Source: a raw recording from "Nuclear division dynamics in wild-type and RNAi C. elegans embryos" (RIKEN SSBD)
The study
A collection of 3D time-lapse recordings of early C. elegans embryos, wild type or with one gene silenced by RNAi, made to measure nuclear division dynamics.

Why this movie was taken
It is one recording of many, not chosen for what it shows, and may be uneventful. It shows one embryo after RNAi of Y49E10.14, which the record calls ani-1; that sequence name is, to our knowledge, normally assigned to pie-1, so the target's identity is uncertain. Imaging is label-free DIC: no fluorescent marker, and grey levels reflect optical relief. The six panels are focal planes of the same embryo, 3.5 µm apart, in reading order, so a nucleus can pass from one panel to the next. Planes are not projected, and objects between them may be missed. Scale 0.158 µm per pixel. There are 177 frames, 40 s apart, from 0 to 117.3 min; time since fertilisation is not recorded, and anterior is not marked. Each frame was shrunk and divided by its median brightness, so overall brightness changes carry no meaning. Sixteen frames are missing and appear black; these are not events.

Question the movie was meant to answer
When and where do nuclei divide in this RNAi-treated embryo, and how does this compare with wild type?

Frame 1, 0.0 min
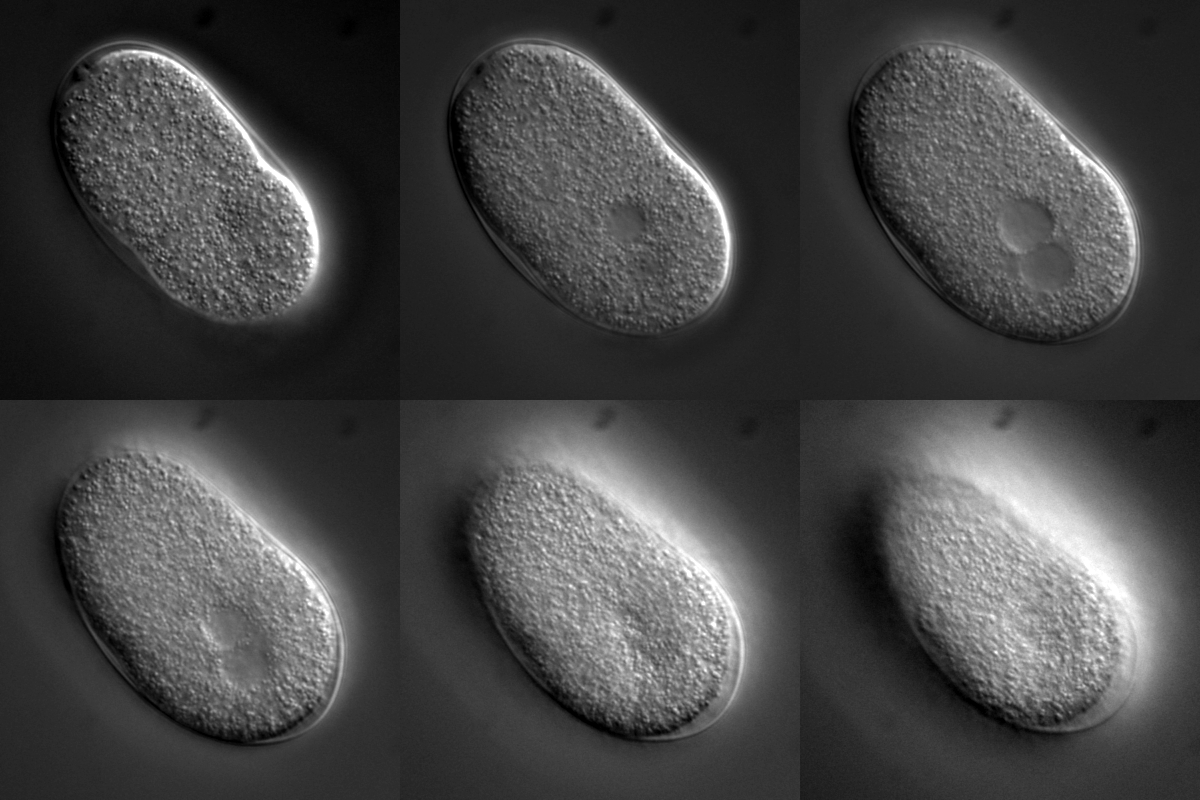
This is a one-cell C. elegans embryo inside its eggshell, caught as the egg and sperm pronuclei meet. Two round, smooth nuclei touch in the third plane; they look clear because their envelopes exclude the yolk granules and lipid droplets that make the cytoplasm grainy. In wild type, the sperm's centrosomes set up the posterior pole, and their microtubules draw in the egg pronucleus, so the two meet off-centre toward the posterior. By that rule the end nearest the nuclei is probably posterior, and a small dark body at the opposite tip may be a polar body, which would mark anterior.

The cell's flank is indented just anterior to the pronuclei, most clearly in the upper planes. This is probably the pseudocleavage furrow, a transient contraction of cortical actomyosin. In other work, strong loss of anillin ANI-1 suppresses this furrow, so its presence argues weakly against such a loss. PIE-1, the other candidate target, mainly represses transcription in the germline, so its loss would not be expected to disturb this stage.

Normally the joined pronuclei next move to the centre and rotate, then a spindle forms and shifts posteriorly, giving a larger AB and a smaller P1. The recording tests whether the timing and placement of that division and later ones hold.

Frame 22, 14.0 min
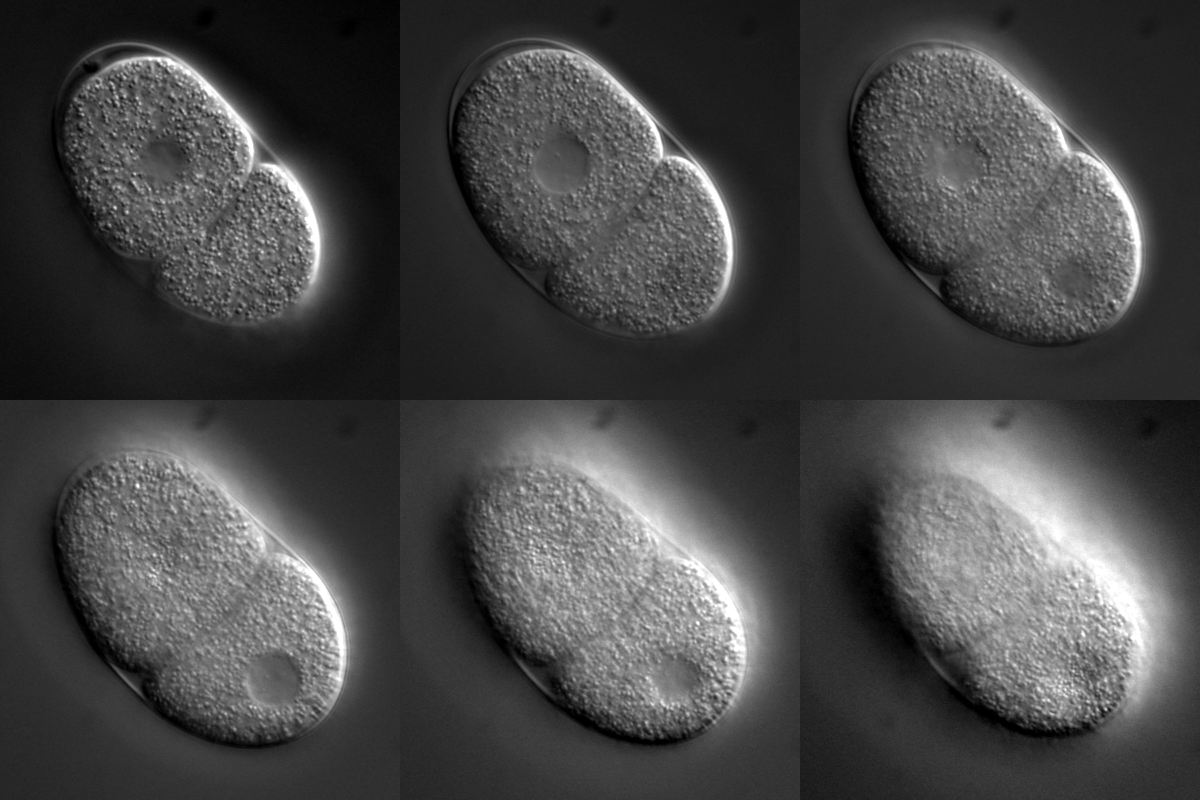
The embryo has completed its first division, and a larger AB and smaller P1 now lie side by side in the shell, each in interphase with one round nucleus. The joined pronuclei reached the cell centre by 2.7 min as the flank indentation relaxed, which supports calling it the pseudocleavage furrow. By 4.7 min their outlines had gone, leaving a granule-poor region stretched along the long axis, as expected of a spindle. By 8.0 min a furrow indented both flanks, posterior to mid-length. By 9.3 min a boundary separated the cells and small clear nuclei were re-forming on either side of it.

In wild type, PAR polarity makes cortical dynein pull harder on the posterior spindle pole, offsetting the cleavage plane; the unequal cells suggest that this works here. P1's nucleus lies closer to the posterior tip and about 7 µm deeper than AB's. A single nucleus seen in each cell argues against gross segregation failure.

Successful cytokinesis does not exclude ANI-1 loss, because other studies find that this division usually completes without it. Loss of anillin instead makes the zygote's normally one-sided furrow close evenly (PMC12013513), but the frames around furrow onset are missing, so this embryo cannot be scored for that.

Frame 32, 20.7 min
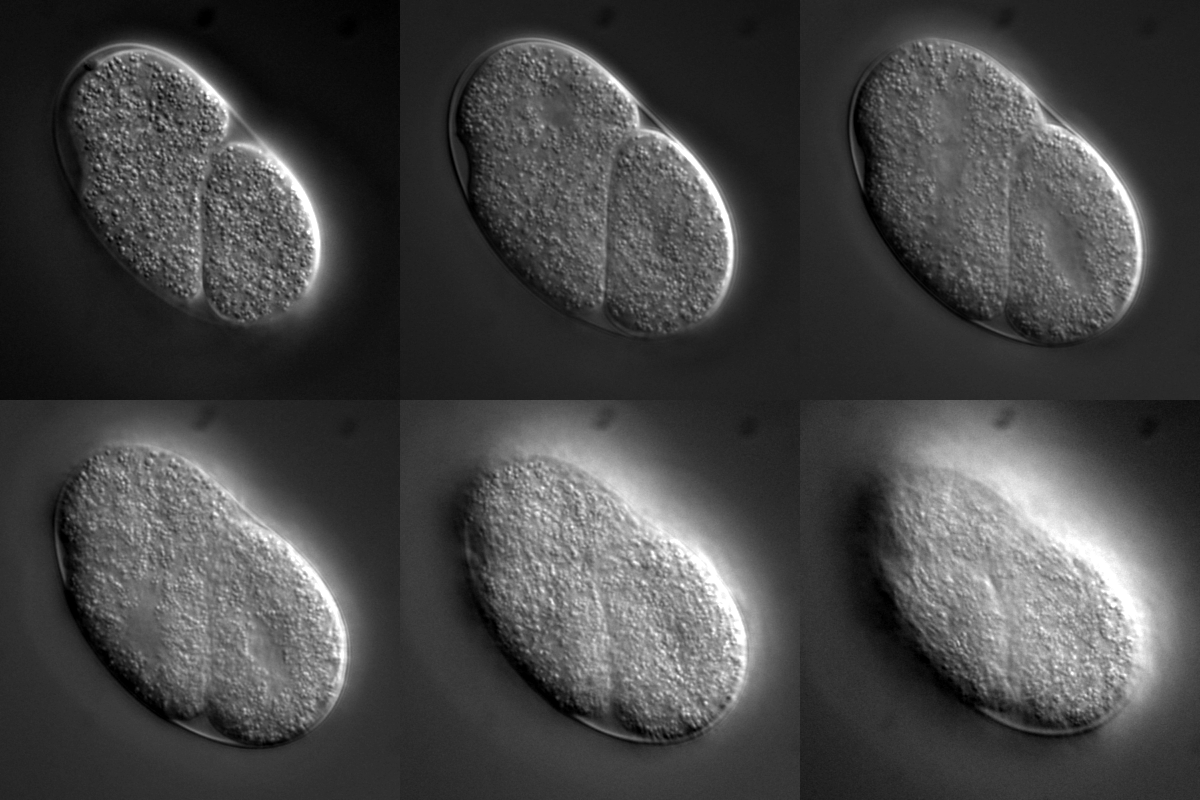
AB has entered mitosis ahead of P1 and by now is in late anaphase or early telophase. Its nucleus shrinks and fades by 18.7 min and is gone at 19.3 min, when P1's is still round; P1's outline disappears by 20.7 min, leaving an elongated granule-poor region, probably a spindle. A lag of one to two minutes fits wild type, where AB's richer supply of PLK-1 and CDC-25 and a replication-checkpoint delay in P1 set the order.

AB rounds up in the deeper planes at 19.3 min. Within the next 1.3 min it lengthens obliquely, swinging the AB–P1 boundary well away from perpendicular to the embryo's axis. Clear zones near AB's opposite ends, at different depths, suggest a tilted, elongated spindle. Confined by the shell, the elongating cell probably skews and displaces P1, as in normal embryos. A dent in AB's outer flank is probably the new furrow. P1's clear region lies roughly along the embryo's axis, consistent with normal spindle rotation.

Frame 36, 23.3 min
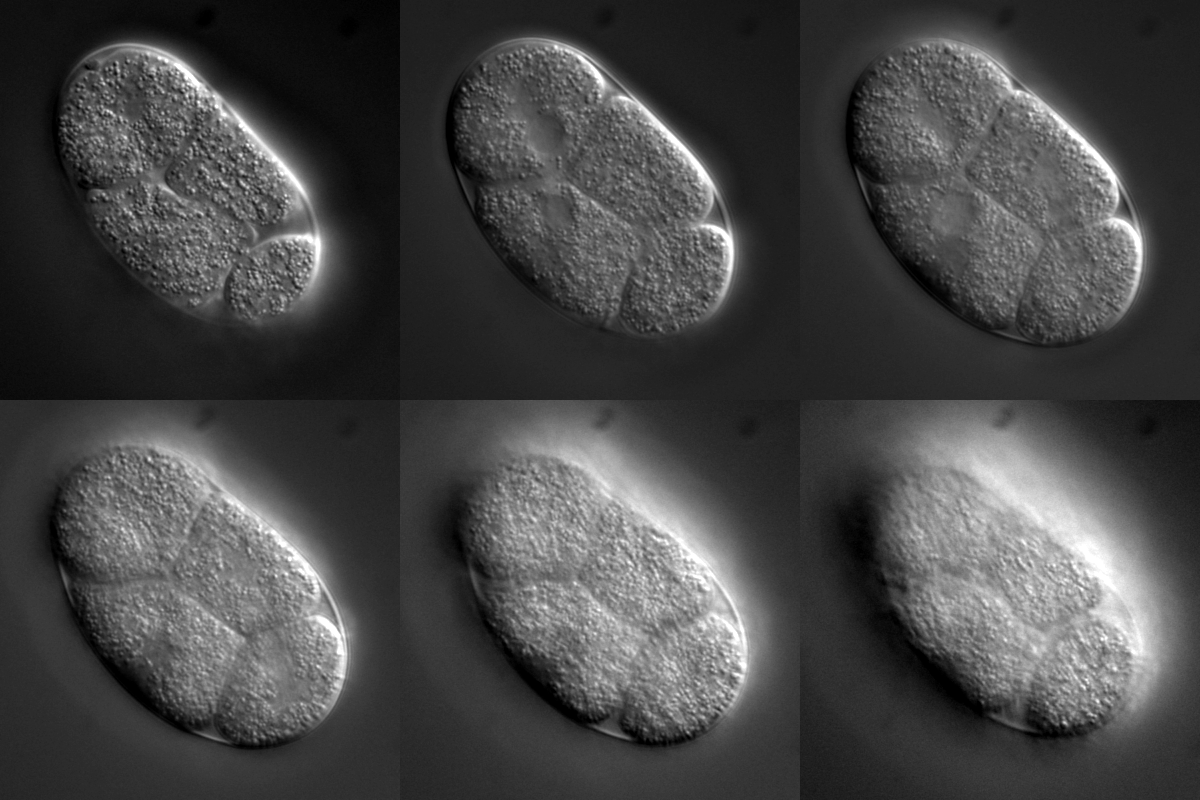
Both cells complete their second division, producing the four-cell embryo. AB's dent was indeed its furrow: by 21.3 min a boundary crosses the deepest planes while higher planes show only a notch on the flank away from P1, and by 22.0 min it spans most planes. In other work, AB's furrow closes from one side because contact with P1 holds back the other, and anillin knockdown makes this closure more even (PMC10709429). The one-sided furrow therefore argues weakly against strong ANI-1 loss.

P1 follows about two minutes later. It lengthens along AB's flank, with separated clear zones by 22.7 min, and is partitioned by 23.3 min into EMS and a smaller P2 at the posterior tip, as expected if its polarity works.

The spindles' different orientations, probably with pressure from the shell, give the normal rhombus: ABp broadly touches EMS, and P2 meets both. ABp thus marks dorsal and EMS ventral. Rounded clear nuclei are re-forming in ABa and ABp near their shared boundary; EMS and P2 still show diffuse clear zones, preserving the lag.

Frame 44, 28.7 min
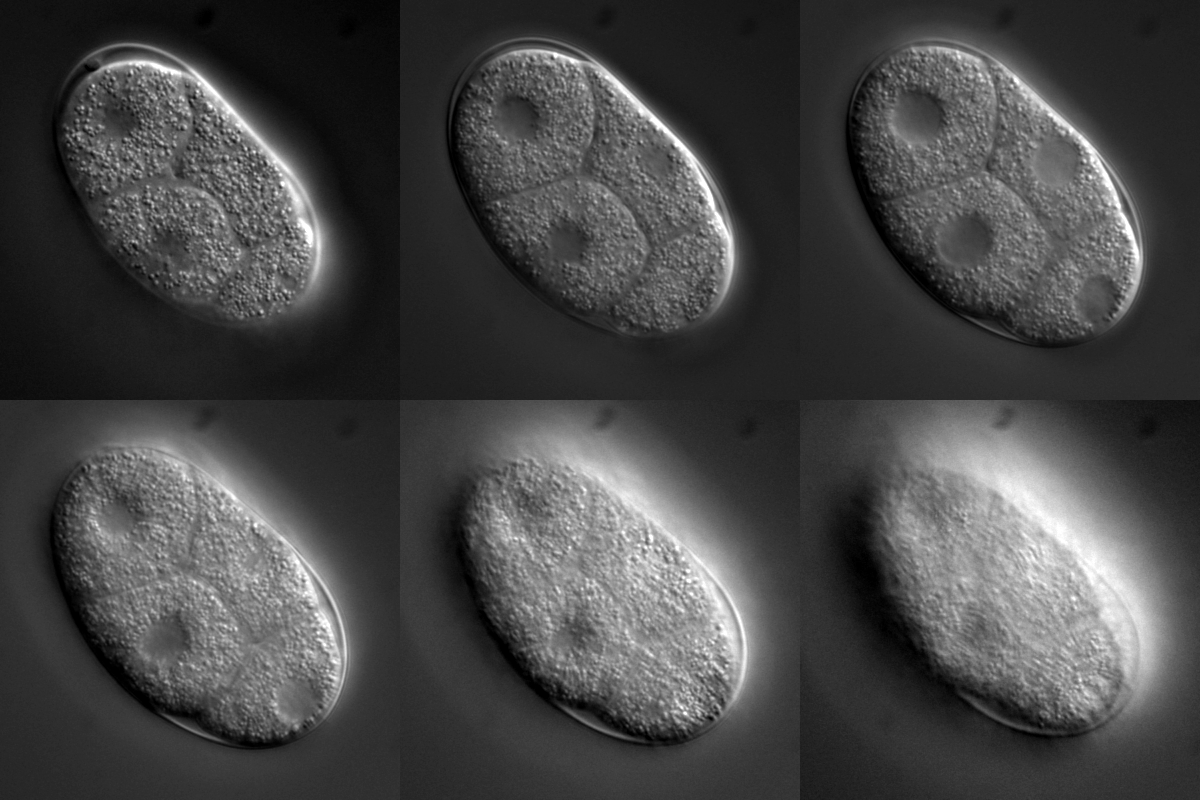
All four cells are now in interphase, each with a single re-formed nucleus, which argues against gross missegregation in the second divisions. The nuclei swell as they import protein and decondense their chromatin. ABa and ABp lead: their nuclei, clear and round by 25.3 min, are about 7 µm across at 28.7 min and have moved from the shared boundary toward the cell centres, probably positioned by centrosomal microtubules. EMS and P2 nuclei become distinct a little later and remain smaller, consistent with the lag and, for P2, less cytoplasm.

The cells also settle against one another. Deep clefts around P2 persist to 26.7 min but have largely closed by 28 min, probably as cortical tension left from cytokinesis relaxes and adhesion spreads the contacts. EMS extends along ABa's flank, while ABp bulges into EMS and P2, suggesting that ABp has the stiffer cortex or is beginning to round up. The AB nuclei remain intact, so mitotic entry is not yet evident. So far, the order resembles wild type.

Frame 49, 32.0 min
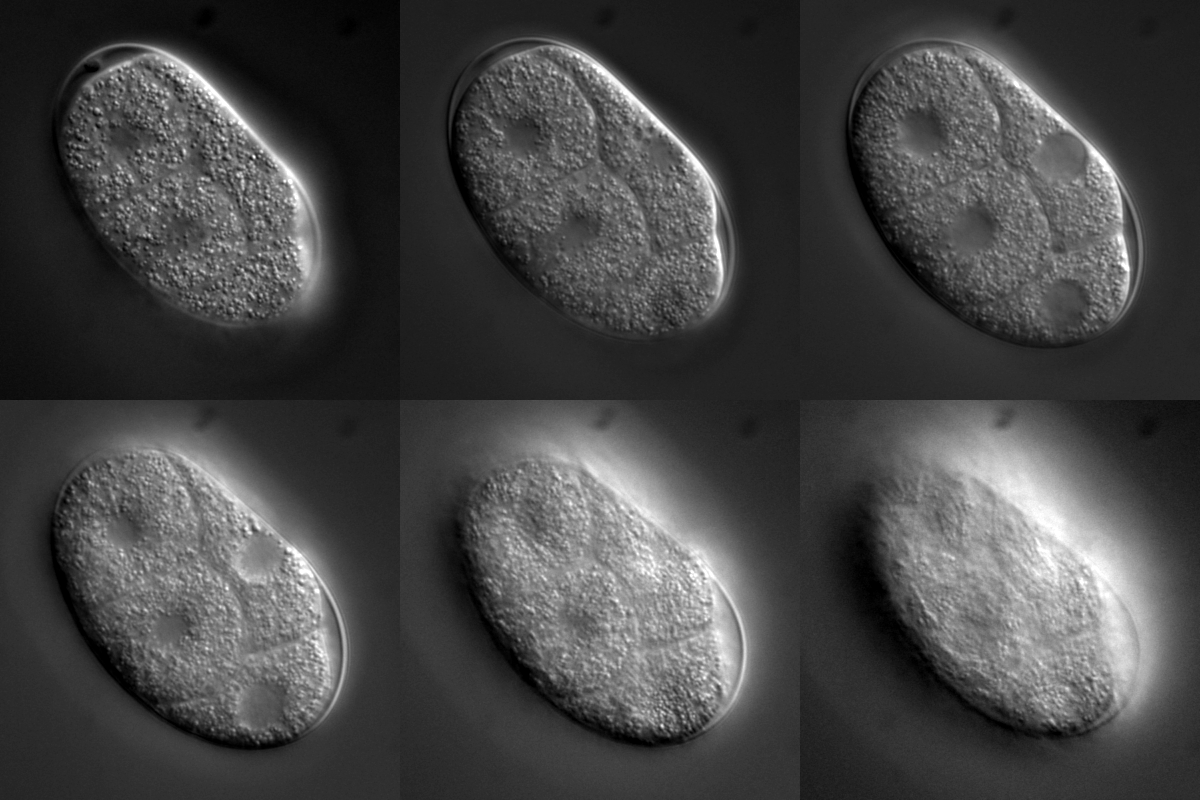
ABa and ABp are probably approaching mitosis together while EMS and P2 remain in interphase. Both AB nuclei stay large and clear through about 30.7 min, then shrink and lose their sharp edges by 32.0 min, as expected when chromosomes condense and envelope breakdown nears. No spindle or furrow is visible yet. EMS and P2 nuclei instead stay crisp and have enlarged, so the AB lineage still leads, as in wild type.

P2 also shifts dorsally within the shell, its nucleus moving about 4 µm. The dorsal gap beside ABp and P2 closes by 30.0 min, while a cleft opens between EMS and P2 on the ventral flank and persists. Cortical tension and ABp's pressure are probable causes, and bulging AB boundaries fit mitotic rounding. P2 keeps contact with both neighbours; in wild type these contacts carry Notch signalling to ABp and Wnt signalling to EMS, neither of which DIC can show.

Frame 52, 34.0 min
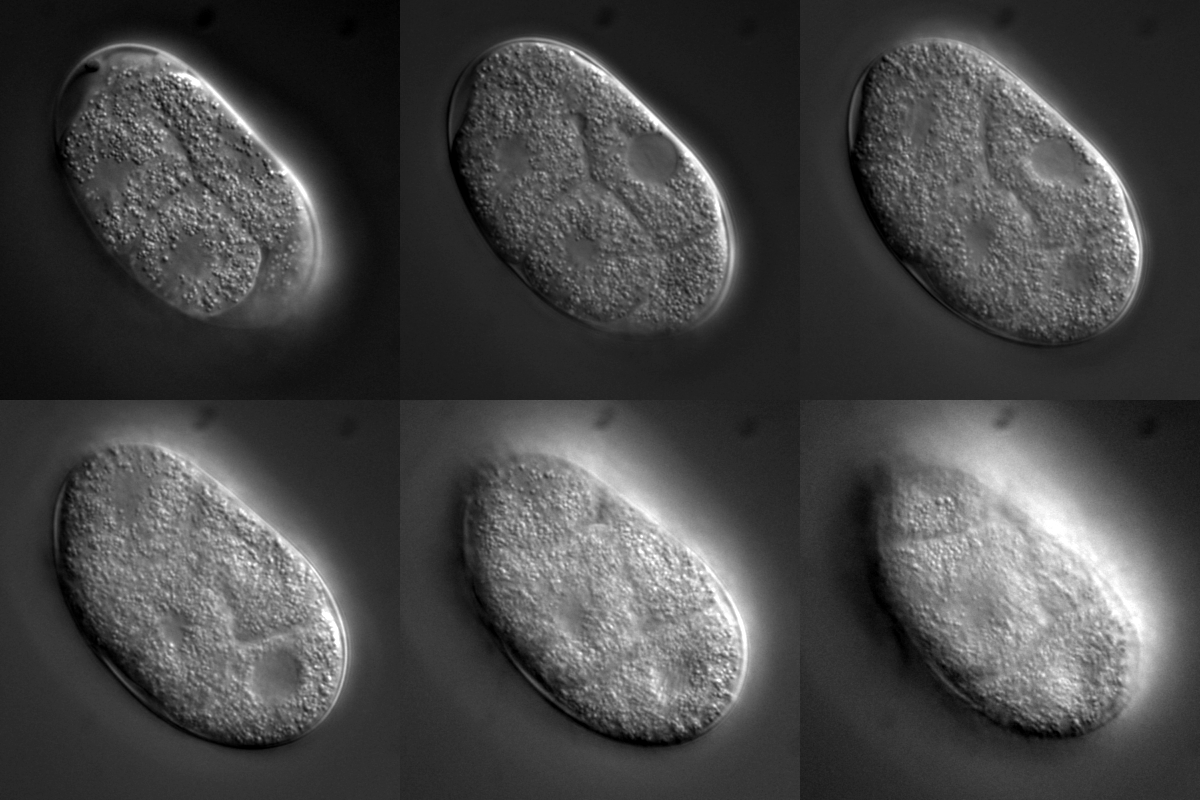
ABa and ABp have entered anaphase together, probably separating their chromosomes through the depth of the embryo. From 32.7 to 33.3 min each keeps only a small granule-poor centre that spans several planes, probably a spindle seen nearly end-on. By 34.0 min the cells have changed shape abruptly: ABp pushes a rounded end with a clear zone into the uppermost plane, and a new sharp boundary crosses the anterior of the deepest plane. Completed cytokinesis is not yet evident.

The AB cells also tilt, with upper ends displaced posteriorly and deep ends anteriorly. In wild type, chiral cortical flows turn ABa and ABp by about 20° during cytokinesis (PMC7394549), which places left daughters anterior; the same process probably acts here, though handedness cannot be confirmed without the imaging direction.

EMS and P2 stay in interphase, but EMS's intact nucleus shifts upward and P2's deeper, probably displaced by the lengthening AB cells, while the ventral cleft closes.

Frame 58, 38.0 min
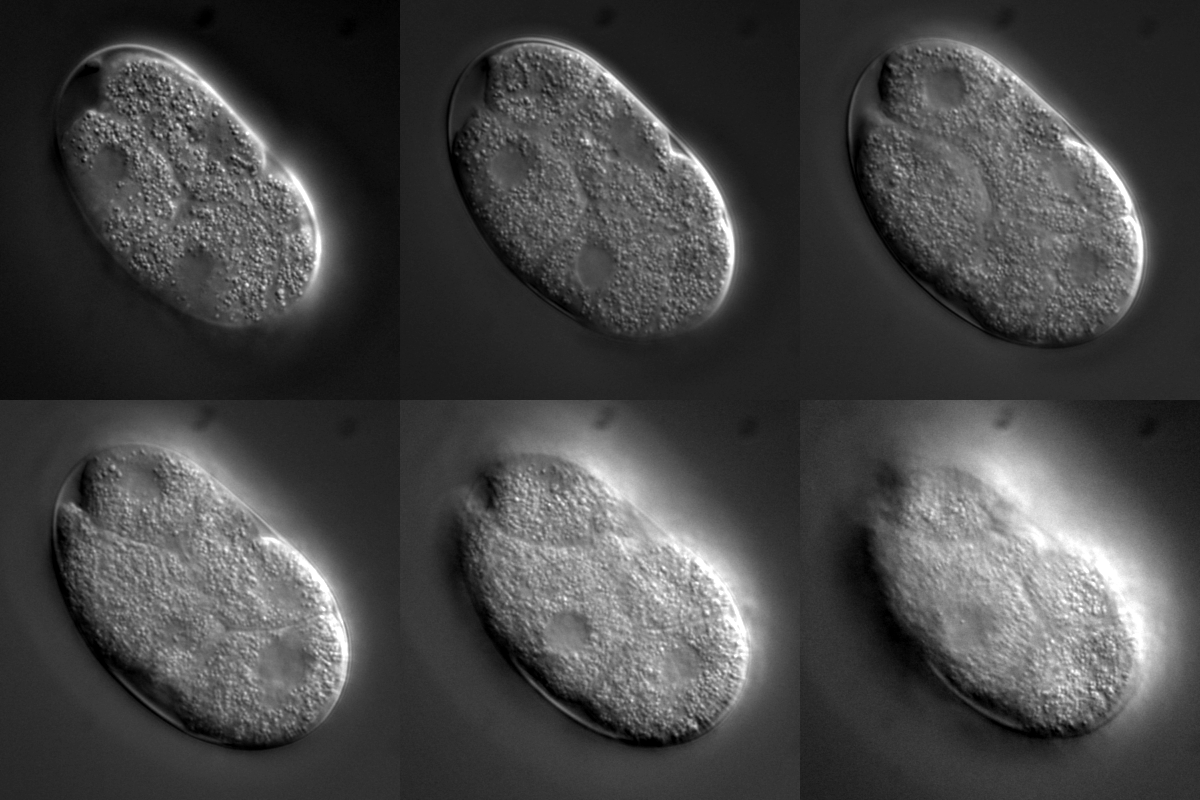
ABa and ABp have divided, giving six cells, and EMS now follows. Each AB cell leaves one daughter in the upper planes and one deeper. Boundaries sharpen between 34.7 and 36.0 min as an anterior AB daughter rounds away from the shell, and four clear nuclei re-form, distinct by about 37.3 min. The deep nucleus lies anterior to its sister in both pairs, by about 2.5 µm in ABa's and 5–7 µm in ABp's, so the skew outlasts cytokinesis, as in wild type.

EMS's nucleus, large and crisp at 34.7 min, then shrinks and blurs, and its outline is lost by about 37.3 min. At 38.0 min a sharp notch appears midway along EMS's ventral flank in several planes, probably its new furrow. That position suggests a cut across the long axis, separating anterior MS from posterior E, as expected if P2's Wnt and Src signals orient the spindle; the spindle itself is not resolved.

P2 still has a recognisable nucleus, preserving the AB, EMS, P2 order. Neither timing nor placement yet looks clearly abnormal.

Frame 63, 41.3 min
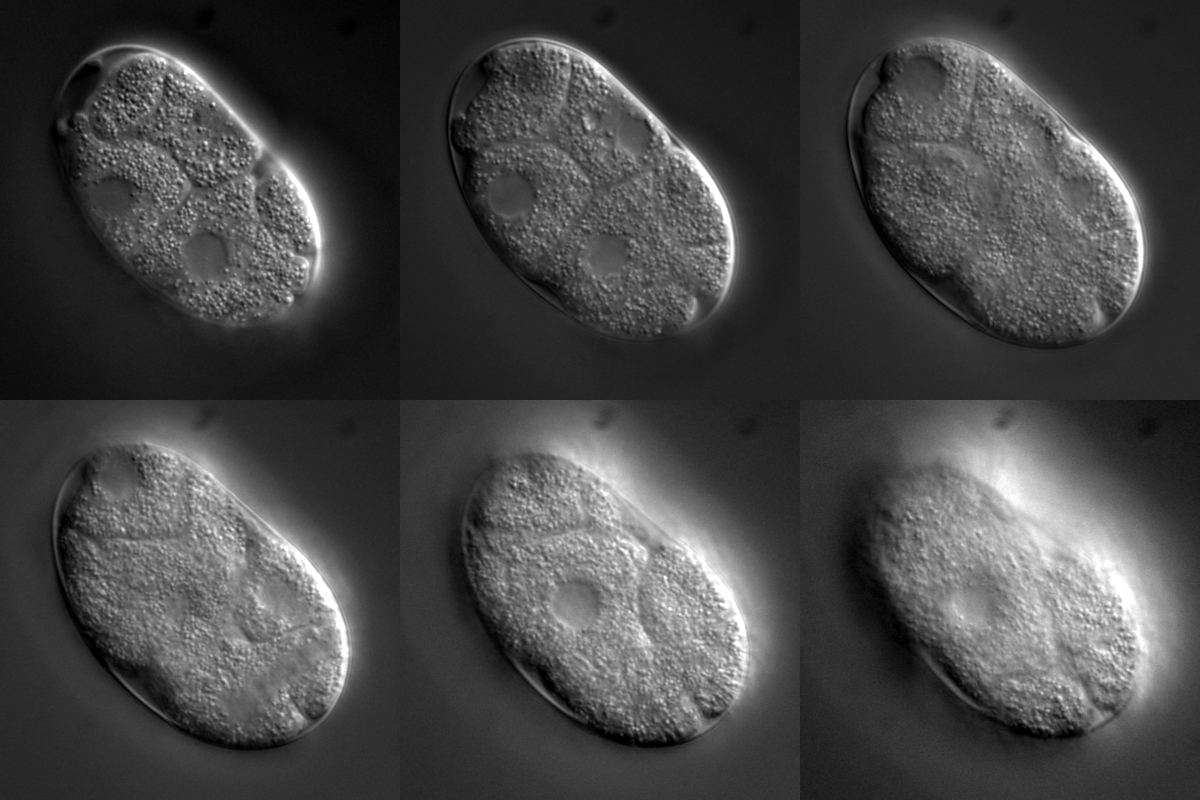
EMS has completed its division and P2 is now dividing. The ventral notch was EMS's furrow: from 38.7 min it deepens into a boundary across several planes, separating MS anteriorly from E posteriorly. A clear nucleus re-forms in each, distinct by about 41.3 min, arguing against gross missegregation.

P2's nucleus is still visible at 38.7 min but gone by 39.3 min, leaving a granule-poor zone, probably the spindle. By 41.3 min this zone is a long band running obliquely between the dorsal and ventral sides, and a notch indents P2's posterior surface across it. P2's furrow thus follows EMS's by about three minutes. The part of P2 ventral to the notch, beside E, looks smaller, as expected if P2 has reversed its polarity to place P3 ventrally and C dorsally, but the cut is unfinished.

The four AB nuclei have grown and sharpened, so those cells remain in interphase. Normal order says little about PIE-1, whose loss mainly alters later fates.

